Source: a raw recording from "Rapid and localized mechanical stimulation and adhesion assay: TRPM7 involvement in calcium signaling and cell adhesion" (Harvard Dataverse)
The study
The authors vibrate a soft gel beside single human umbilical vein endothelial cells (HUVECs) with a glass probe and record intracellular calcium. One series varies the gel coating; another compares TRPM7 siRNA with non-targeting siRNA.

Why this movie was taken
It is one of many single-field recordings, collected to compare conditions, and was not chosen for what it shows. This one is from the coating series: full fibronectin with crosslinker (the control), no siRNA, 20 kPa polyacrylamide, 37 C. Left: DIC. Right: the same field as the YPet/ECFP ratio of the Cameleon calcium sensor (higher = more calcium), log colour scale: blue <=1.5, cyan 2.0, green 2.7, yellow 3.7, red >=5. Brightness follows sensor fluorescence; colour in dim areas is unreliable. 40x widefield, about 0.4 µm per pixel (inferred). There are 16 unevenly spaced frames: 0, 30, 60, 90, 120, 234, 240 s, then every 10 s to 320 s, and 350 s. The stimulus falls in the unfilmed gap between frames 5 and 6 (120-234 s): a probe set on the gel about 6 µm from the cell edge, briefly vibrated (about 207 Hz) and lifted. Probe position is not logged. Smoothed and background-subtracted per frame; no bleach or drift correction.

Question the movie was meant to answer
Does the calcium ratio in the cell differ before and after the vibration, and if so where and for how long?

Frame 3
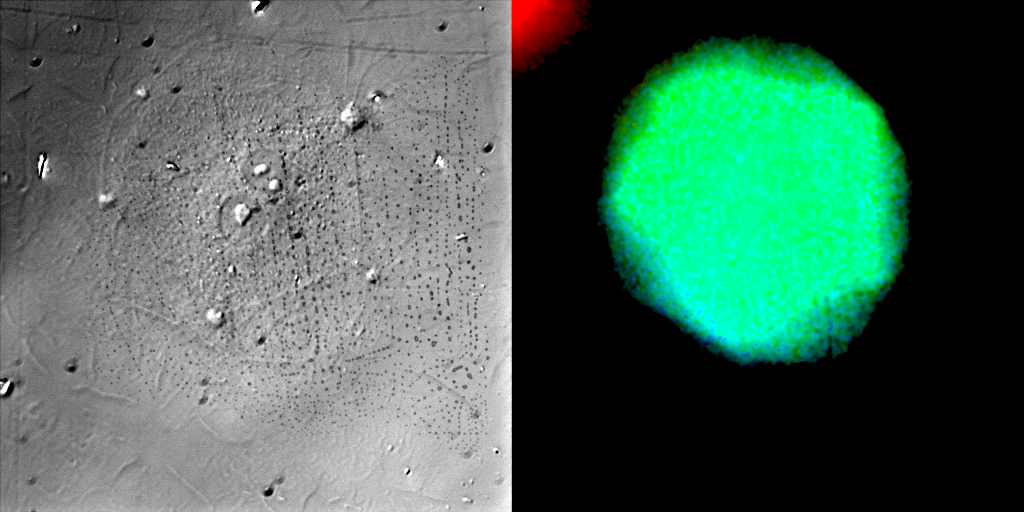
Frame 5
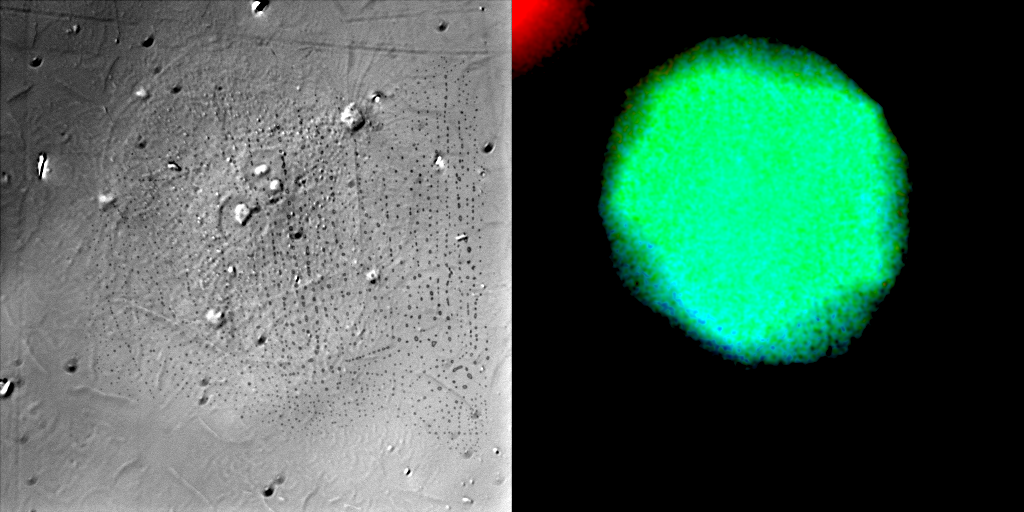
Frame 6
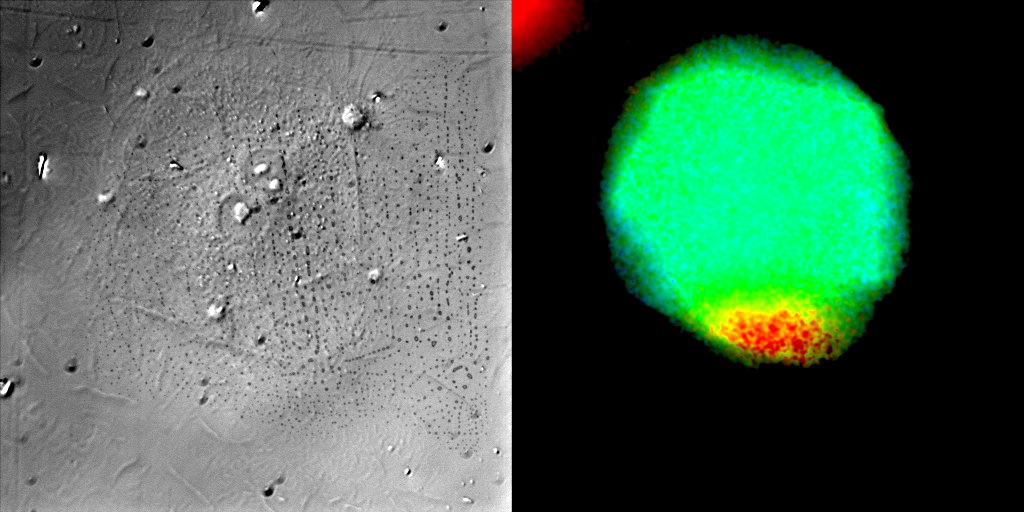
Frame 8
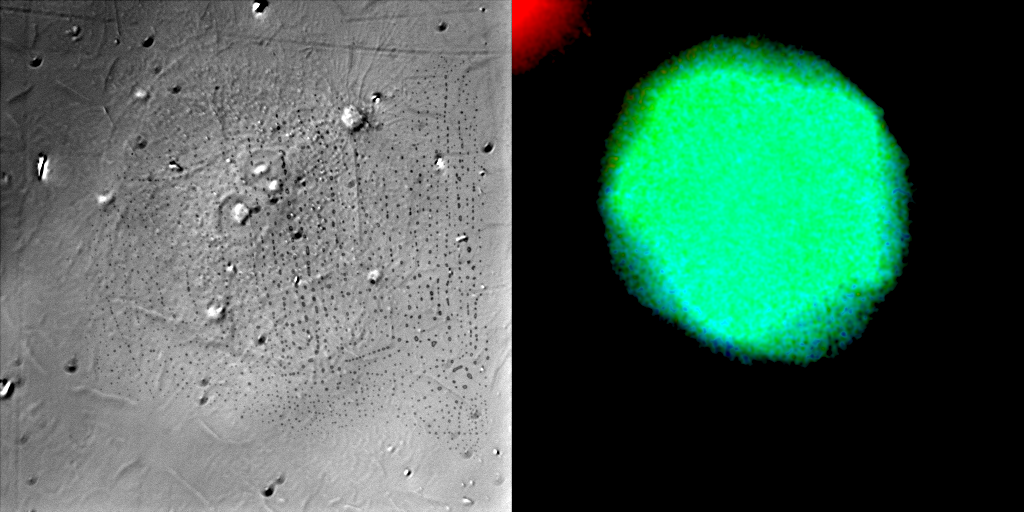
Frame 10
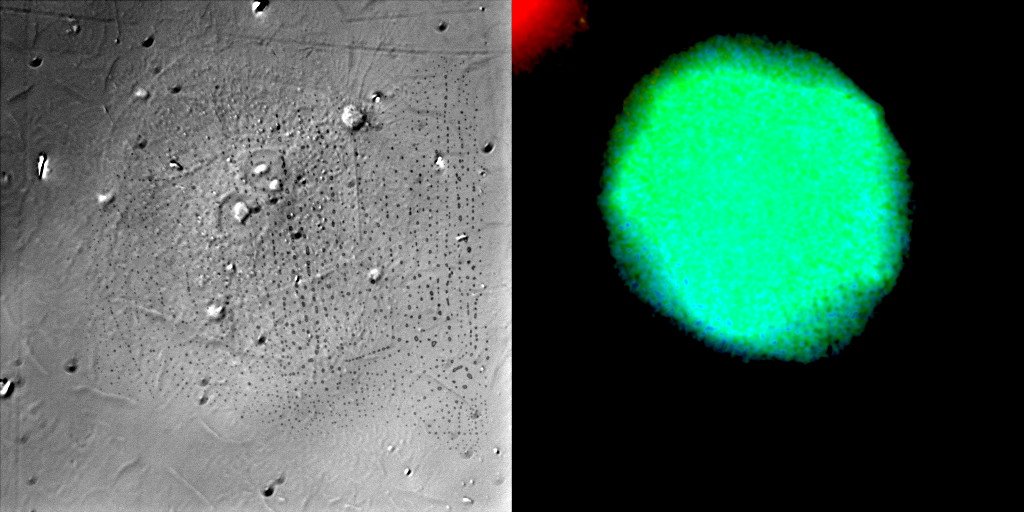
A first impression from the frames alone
A strong calcium rise stays confined to one margin and never reaches the nuclear region in any filmed frame. Seen: in the first frame after the stimulus (234 s by schedule) the marginal patch averages about 4.5 against its own baseline of about 2.2. It falls to half height about 23 µm in and fades by about 45 µm, while the nuclear region stays at about 2.3. Established: earlier HUVEC work cited in the notes found mostly global responses to a similar probe, with local ones becoming the main type when stores or phospholipase C were blocked. Inference: this untreated control cell may have failed to cross the threshold for regenerative store release despite a large local load. Its unusually broad spreading or its possible two nuclei could have diluted or isolated the load. A small membrane tear is an alternative.

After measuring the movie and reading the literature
Gel vibration raises calcium at one cell edge
After the gel beside it was vibrated, this blood-vessel cell showed a strong calcium rise at one edge that cleared within about 15 seconds without reaching the nuclei in any filmed frame, which is the typical response described in the source paper.

What cannot be tested comes first: the vibration was not filmed, nothing was blocked and no membrane dye was used, so the cause of the confinement stays open.

What is seen is clear. In the first frame after the stimulus one margin of this HUVEC rises from about 2.2 to 4.5, is at 2.7 six seconds later and back at 2.2 by 250 s. The nuclear zone does not change, nor do the middle and far thirds (+0.5% and -0.2%). Half height is about 22 um from the edge at the inferred pixel size. Drift is at most 0.2 px, and the same decoding reads an unmistakable whole-cell wave in another movie.

It is not an exception. By thirds, 5 of 6 cells including this one start with a response that stays out of the far third. By the stricter test of a flat cell centre it is 3 of 6, so this cell lies at the confined end. It is also the fastest to clear: its patch is below half in 6 s, against 15-96 s in the others. The source paper states that in most controls calcium rises near the probe tip and is weaker farther away, and captions this as typical. The first reader's yardstick was the lab's 2011 paper, where untreated cells were 80% global and 20% local with a probe inserted 25 um into the gel and vibrated sideways.

The suggested refutation, a wave that passed unseen, is unlikely. The one fully filmed early wave held the cell centre at the top of the scale for at least 18 s and had not cleared 38 s after the first frame, and imaging resumed immediately after stimulation. This is an inference from one wave.

Local entry with fast clearance is sufficient, but whether stores failed to reach threshold is untested. Broad spreading is not supported as the reason: the two broadest cells had whole-cell waves, though one of them was local at first. Mononucleate-looking cells also respond locally.

A tear remains possible. One DIC feature jumped about 2 um inwards, the lower edge withdrew, and brightness at the patch edge fell 14% while the far third did not. Retraction would do the same, interior brightness fell only 2-3%, and quick recovery argues against a lasting leak.

Conclusion: a real, clean example of the response the paper already reports; low interest. FN C4, where a spot left at the margin brightens before a whole-cell wave about two minutes after the first local response, is the more unusual lead.

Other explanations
(1) A whole-cell wave passed in the unfilmed gap and left a remnant. About 8%. For: the gap is 114 s, and in 2011-04-27 C3 a marginal remnant outlasts the wave. Against: imaging resumed immediately after the vibration and probe lift; the filmed wave in C3 kept the cell centre at 5 or above from 188 to 206 s and at 2.9 at 226 s, slow beside a patch that halves within 6 s. Needed test, continuous imaging, cannot be run. (2) A small membrane tear, as cause or contributor; it overlaps with the local explanation. About 20%. For: inward jump of one DIC feature, edge retraction, and a 14% brightness loss confined to the patch edge, as sensor leak would give. Against: ratio back to baseline within about 16 s; interior brightness fell only 2-3%, so retraction can explain the edge loss; 7 of 8 tiles is not counted singly, but the tile median is still; in osteoblasts local rises went with deformation and puncture gave global ones (PMC4168753). Needed test, an impermeant dye, cannot be run. (3) Broad spreading or two nuclei kept it local. Not supported. The two broadest measured cells (16,500 and 16,900 um2, both cut by the image border) had whole-cell waves at some point; the four local-only cells measure 5,600-11,600 um2 including this one. For the rival: FN C4, the broadest, was local at first, and this cell is the broadest of the four local-only cells. Other local responders look mononucleate. Six cells and two coatings only remove the need for it. (4) Display, drift or focus artefact. Below 2%: flat baseline, drift at most 0.2 px, and the same decoding reads a true global wave.

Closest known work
Nearest: PMC4422584 (source; opened): same gel, cell type, sensor and vertical 207 Hz vibration; reports local transients as the usual control response. What is left as new is only a decay length and a clearance time for one cell. PMC3203865 (same lab, 2011; opened): horizontal vibration, probe 13 um from the cell and 25 um deep; untreated HUVECs gave 80% global and 20% local responses, and local ones were the majority after thapsigargin, U73122, Gd3+ or ML-7. It already reports local responses in untreated cells and proposes PLC/IP3 store release for global ones. PMC4168753 (osteoblasts, AFM; opened): local rises (about 2 s recovery) on deformation, global ones on micro-injury; different cell and contact. PMC6692577 (abstract only): endothelial TRPV4 entry is highly localized and can recruit IP3-receptor release; agonist, not vibration.

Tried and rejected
Drift as a cause: at most 0.2 px. A small whole-cell rise hidden under the patch: middle and far thirds within baseline noise. Spread area as the reason for staying local: not supported in six cells. The first thirds and area values for 2011-04-27 C6 (far +23%, 9,200 um2) came from a mask that reached neighbouring cells; with those cut off the far third is +2.1% and the area 6,000 um2. A margin pull-in as a general companion of local responses: not shown; near-patch tiles in FN C3 and FN C4 did not move (at most 0.1-0.2 px), and in 2011-04-27 C3, C5 and C6 the baseline tiles were already unsteady. Dating the stimulus by extrapolating the decay: not used, because the sensor is non-linear and partly clamped.

